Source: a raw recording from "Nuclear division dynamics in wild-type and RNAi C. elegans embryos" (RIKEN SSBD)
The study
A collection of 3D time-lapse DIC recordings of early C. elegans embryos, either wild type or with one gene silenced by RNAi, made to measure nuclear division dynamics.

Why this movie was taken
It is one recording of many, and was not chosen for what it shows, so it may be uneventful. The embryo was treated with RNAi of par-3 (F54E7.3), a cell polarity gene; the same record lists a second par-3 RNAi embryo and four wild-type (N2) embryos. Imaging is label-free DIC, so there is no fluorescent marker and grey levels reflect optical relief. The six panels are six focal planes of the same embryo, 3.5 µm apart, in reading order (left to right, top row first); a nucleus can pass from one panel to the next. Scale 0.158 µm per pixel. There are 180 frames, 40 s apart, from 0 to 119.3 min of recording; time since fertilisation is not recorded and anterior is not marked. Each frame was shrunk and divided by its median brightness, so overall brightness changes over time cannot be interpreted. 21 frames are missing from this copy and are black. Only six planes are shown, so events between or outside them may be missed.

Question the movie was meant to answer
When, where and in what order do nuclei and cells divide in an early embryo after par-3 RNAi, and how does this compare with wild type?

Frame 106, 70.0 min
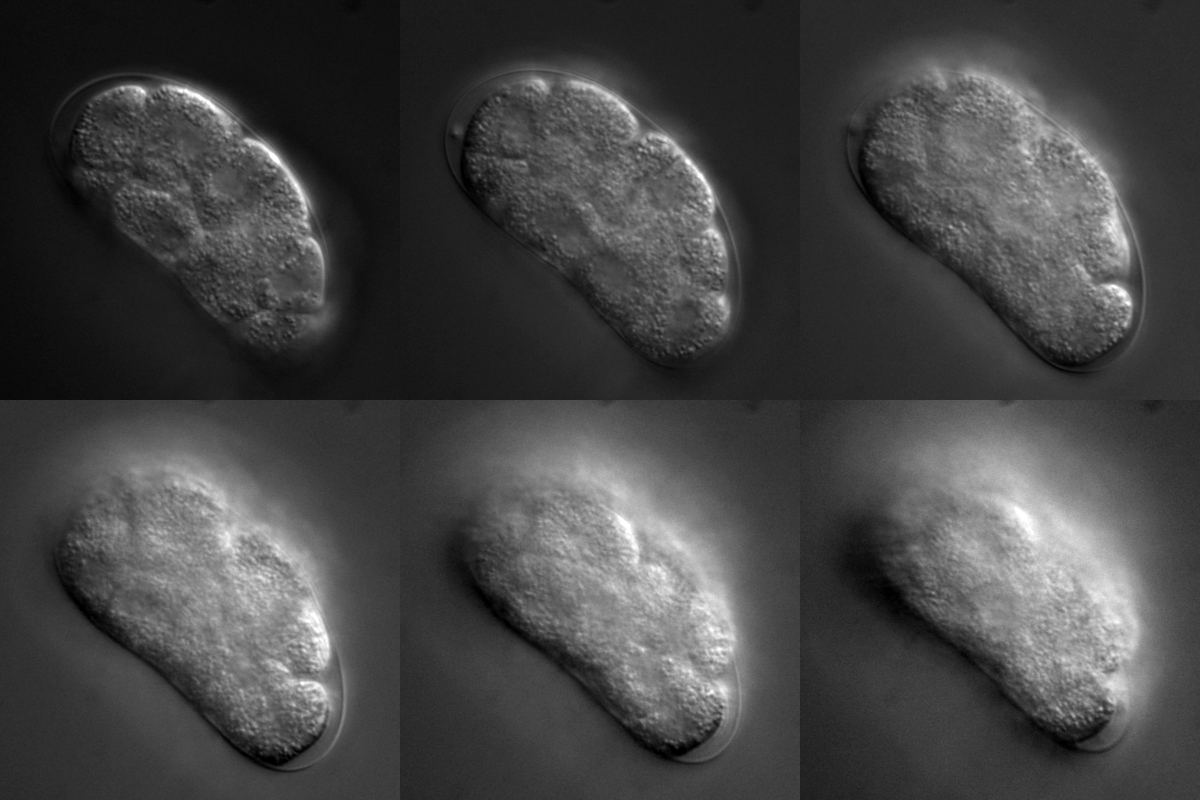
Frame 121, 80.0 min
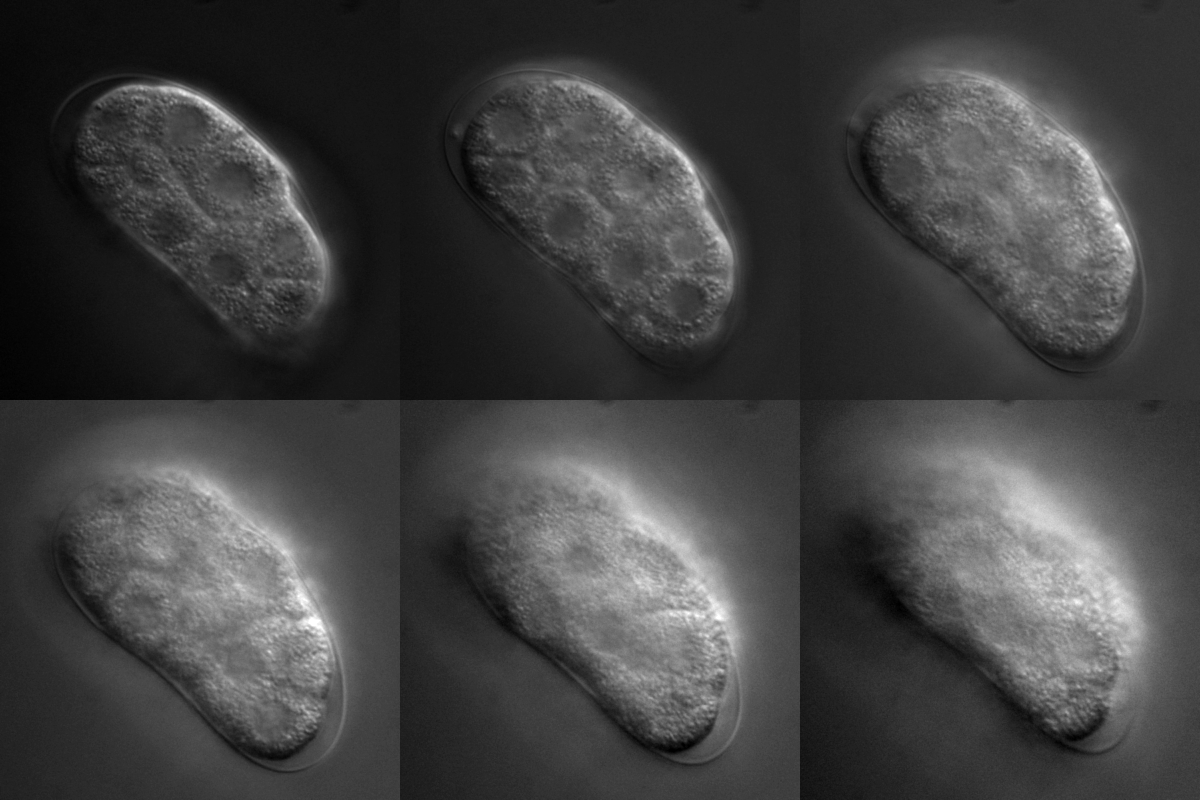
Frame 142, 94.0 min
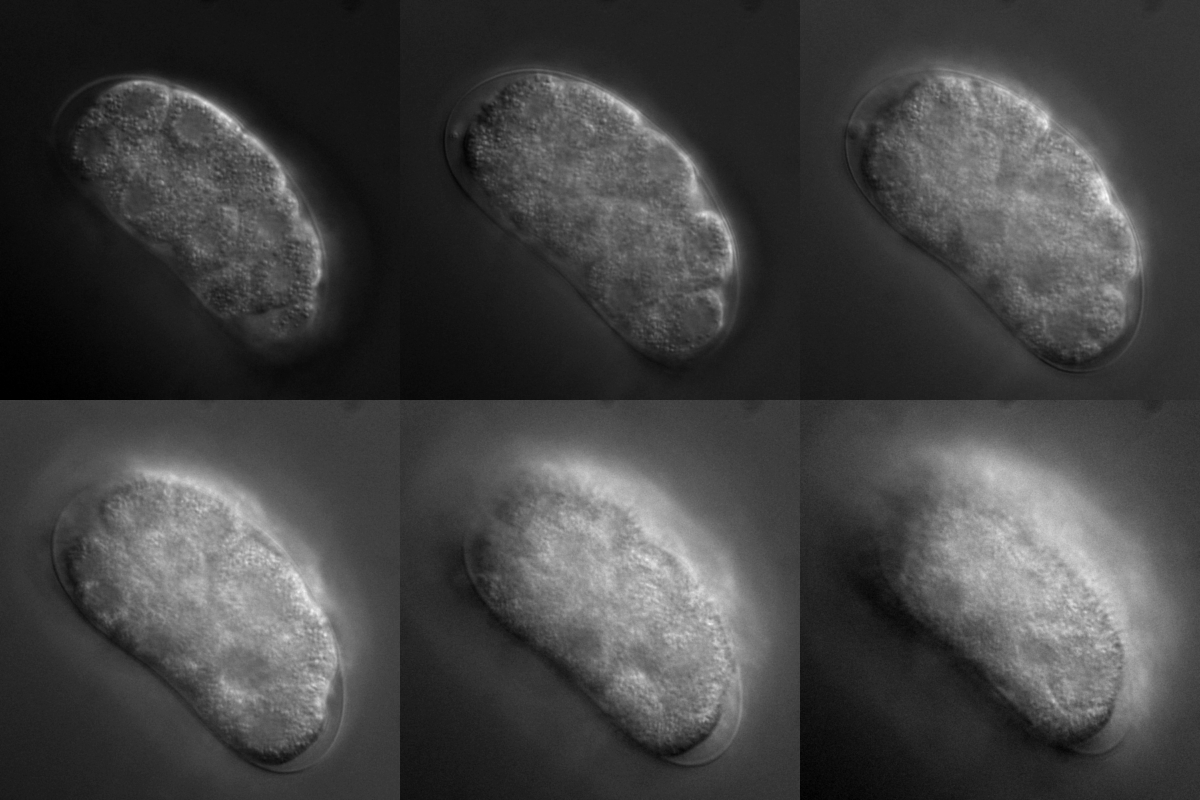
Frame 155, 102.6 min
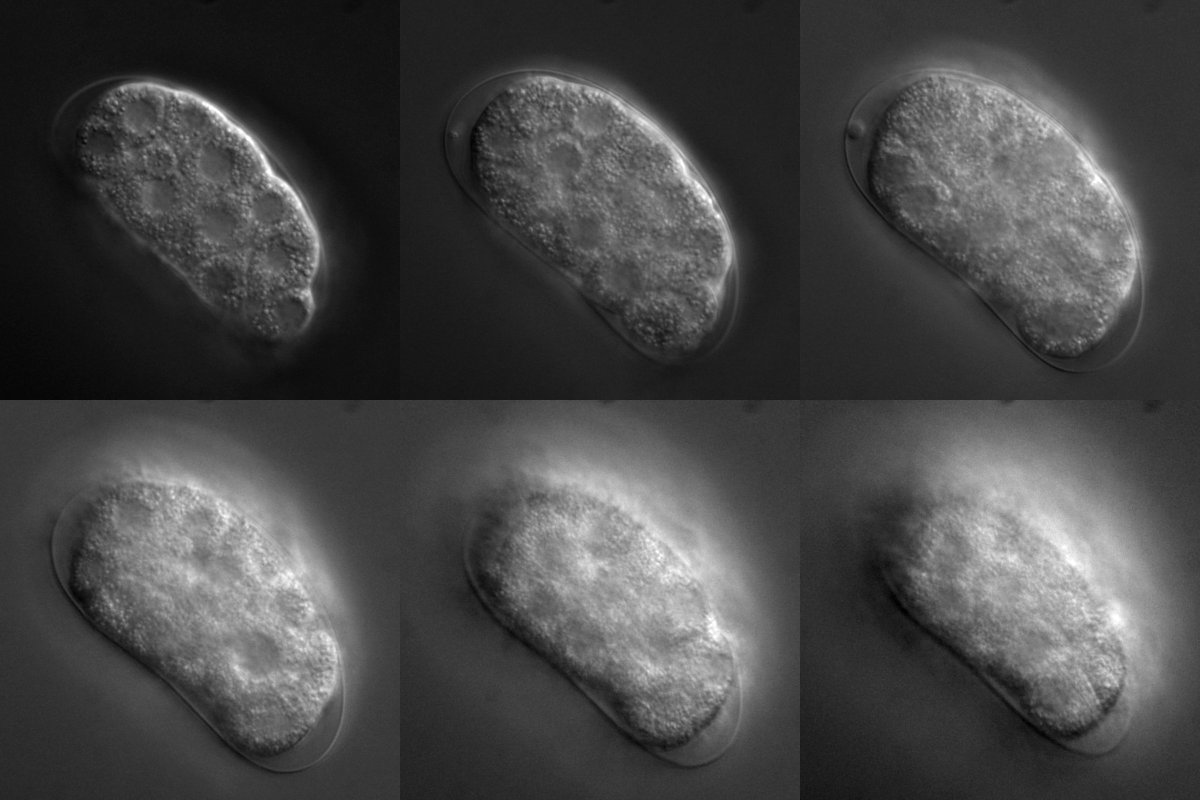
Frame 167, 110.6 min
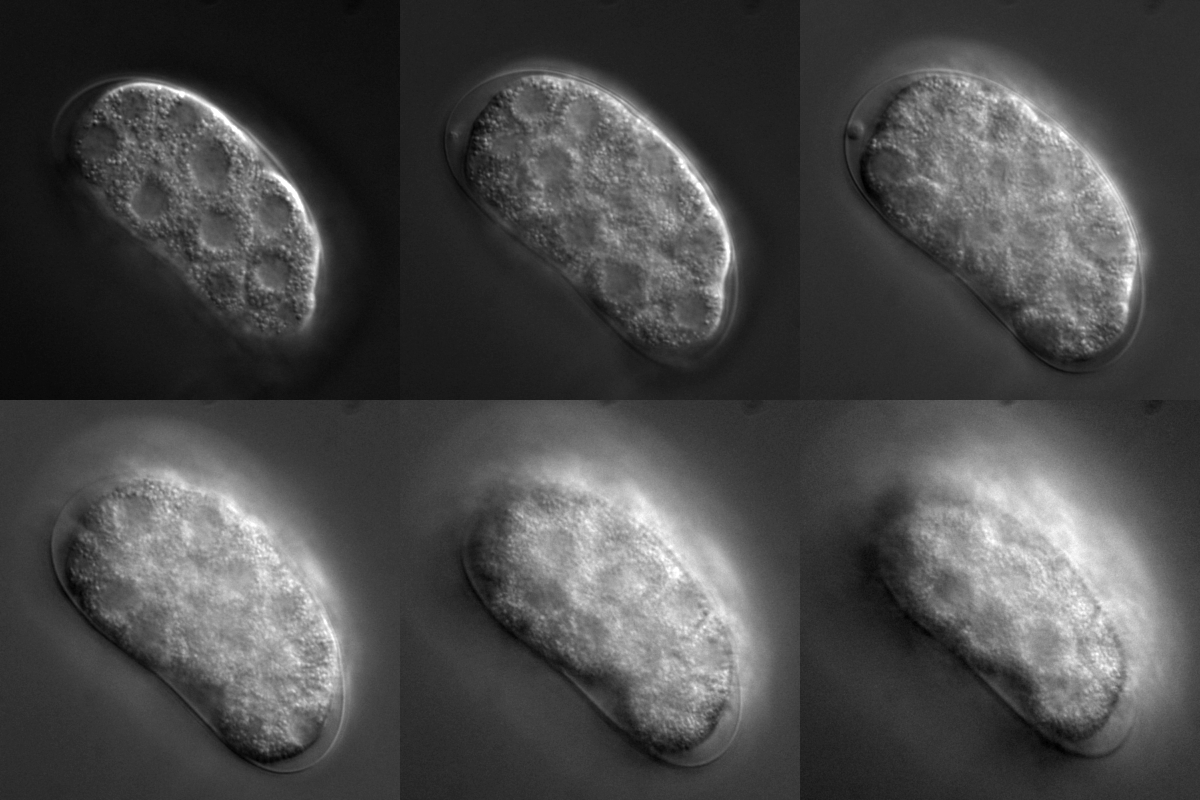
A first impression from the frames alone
Two posterior cells keep a cycle of about 35 min or more although the early divisions look depolarised. Seen: the tip nucleus is traceable from about 75 min, stays round through the round at 86.6-89.3 min and loses its outline at 103.3-104.0 min. Two nuclei lie at the tip by 108.6-110.6 min. The deep central posterior nucleus lasts to about 105.3 min and is gone by 106.6 min. Shallow cells in the same period take about 22 min. Earlier lags were about 0.7, 1 and 2 min, so delay does not grow smoothly: most cells stay close together while two separate sharply. Known: wild-type gut and germline precursors have long cycles, but PAR-3 loss should equalise early timing. Inference: a lineage-like timer may switch on around the sixteen-cell stage without a size difference or timing lag at the first division, through residual polarity or later cell signalling. Slow cycling from a local defect such as DNA damage is an alternative.

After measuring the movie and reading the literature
Two rear cells skip one division round
In one of two worm embryos treated to remove the polarity gene par-3, two neighbouring rear cells kept their nuclei about 32 to 35 minutes while the neighbours measured beside them kept theirs 17 to 20 minutes, and the reason is not known.

Not established first: the cause. Repetition came out against the claim (0 of 1 further par-3 embryo), and cell fate and knockdown strength cannot be read from label-free images.

A par-3-depleted embryo should lose the early differences between front and rear cells. Here the first two cells look about equal and the next two spindles both lie along the long axis, nearly together. The question was whether two posterior cells later cycle much more slowly than neighbours.

In this embryo they do. The tip nucleus appears at 70.7-72 min and is lost at 103.3-104.0; that cell furrows and two nuclei follow. The deep nucleus is visible by 72 min and lost at about 106-107. Nuclei are poor in granules. Tested against random cytoplasm in each frame, both sites stayed nucleus-like in 17 of 17 frames between 90 and 102.5 min, while three comparators rose sharply at the usual round, and both sites then lost the signal, the tip at 104 and the deep one at about 107-109 min. Automatic seeding adds that 9 of 15 nuclei divided on time; 5 were unreadable. Lifetimes are about 32 and 35 min against 17-20. Earlier free tracking was noisier, with tip values near the breakdown level at 86-88 and 95 min.

The pattern resembles a normal feature: the two wild-type E daughters have cycles of 40-42 min against 22-24 for MS daughters, and one posterior nucleus in an N2 movie lasts until 93-95 min from a birth near 54 min read by eye. The slow cells may be sisters, starting about 8 µm apart below one posterior mother, but frames are missing at their birth.

The wider reading is weak. In the second par-3 embryo 12 of 15 seeded nuclei completed the round by about 98 min and three were uninformative. Thus 1 of 2 embryos shows the effect. Residual polarity after incomplete RNAi would give one posterior cell its usual fate. Local replication stress is a further rival, since posterior lineage cells respond to it most, though orderly division argues against it. Six planes cannot show every nucleus, so "only two cells" is not claimed.

I judge a lineage-type programme about 55% likely, an E-like pair about 35%, and a timer independent of early polarity about 12%. Searches found no open report of this pattern after par-3 loss, but classical par papers are mostly outside this corpus. Full-depth lineaging of several par-3 null embryos with an end-1/end-3 reporter would decide.

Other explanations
1) Incomplete par-3 knockdown leaving residual polarity (about 50%; overlaps with the best explanation as its source). For: pseudocleavage furrow at 3-4 min, small posterior lags earlier as the first reader noted, second embryo differs. Against: first two cells look about equal and second-division spindles both lie along the long axis; cell sizes were not measured. 
2) D- or P4-like long cycle in one or both (about 15%). For: tip position, and a D-like cycle would be near this length (from memory). Against: these cells are born later and smaller in wild type. 
3) Local DNA damage or replication stress (about 20%). For: effect in only one embryo; P-lineage cells are delayed most by replication stress (PMC5058509). Against: nuclei stay clear, divide in an orderly way, no bridge or fragment seen. 
4) Replacement by a drifting nucleus (tip under 5%, deep about 7%). Against: no gap in the cytoplasm-null test at 90-102.5 min (17/17 frames each) and near frame-by-frame images. 
5) General slowing. Against: neighbours in the same frames divide on time.
6) Display or excerpting artefact. Only six planes were kept and frames were shrunk and brightness-normalised. No projection or averaging is involved, and brightness scaling cannot create a granule-free disc that persists at one place. Missing planes could hide other slow cells or a second slow pair in the other embryo, so exclusivity, not persistence, is exposed to this.

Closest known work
Nearest opened: PMC4152275 (passages). Wild-type Ea and Ep have a long cycle (40-42 against 22-24 min) through P2-EMS signalling and WEE-1.1. Same: two cells at the same stage skipping about one round. Differs: normal polarity; the passages I requested contained no par-3 data. What is left as new: a similar pair in one par-3 RNAi embryo, cause unknown. 
PMC4501849 (opened, passages): RNAi screen of sister-division asynchrony; no par-3 result in the passages returned. 
PMC5058509 (opened, passages): replication-stress delay is strongest in the P lineage; supports the damage rival. 
PMC7255879 and PMC7859328 (not opened, abstracts): early CYB-3 and PLK-1 asymmetries. 
From memory, untested: classical papers report altered SKN-1 and PIE-1 and variable gut formation in par-3 mutants, which would make occasional E-like long cycles expected.

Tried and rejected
Free tracking was noisy for tip and deep nuclei and in places followed daughters, so the conclusion now rests on fixed positions with a cytoplasm null and images. Those positions were chosen by eye from the images; the deep nucleus was not found by automatic seeding. Apparent late nuclei in the second par-3 embryo: the one at (315,186) was a jump onto a neighbour, and the one at (269,131) lost its clear area by 95 min. Wild-type control: three of four seeds merged onto one nucleus and one seed jumped, so only one control nucleus is claimed. Sister assignment could not be settled because frames 104, 105 and 108 are black. Checks returned no pictures. Cell sizes were not measured.

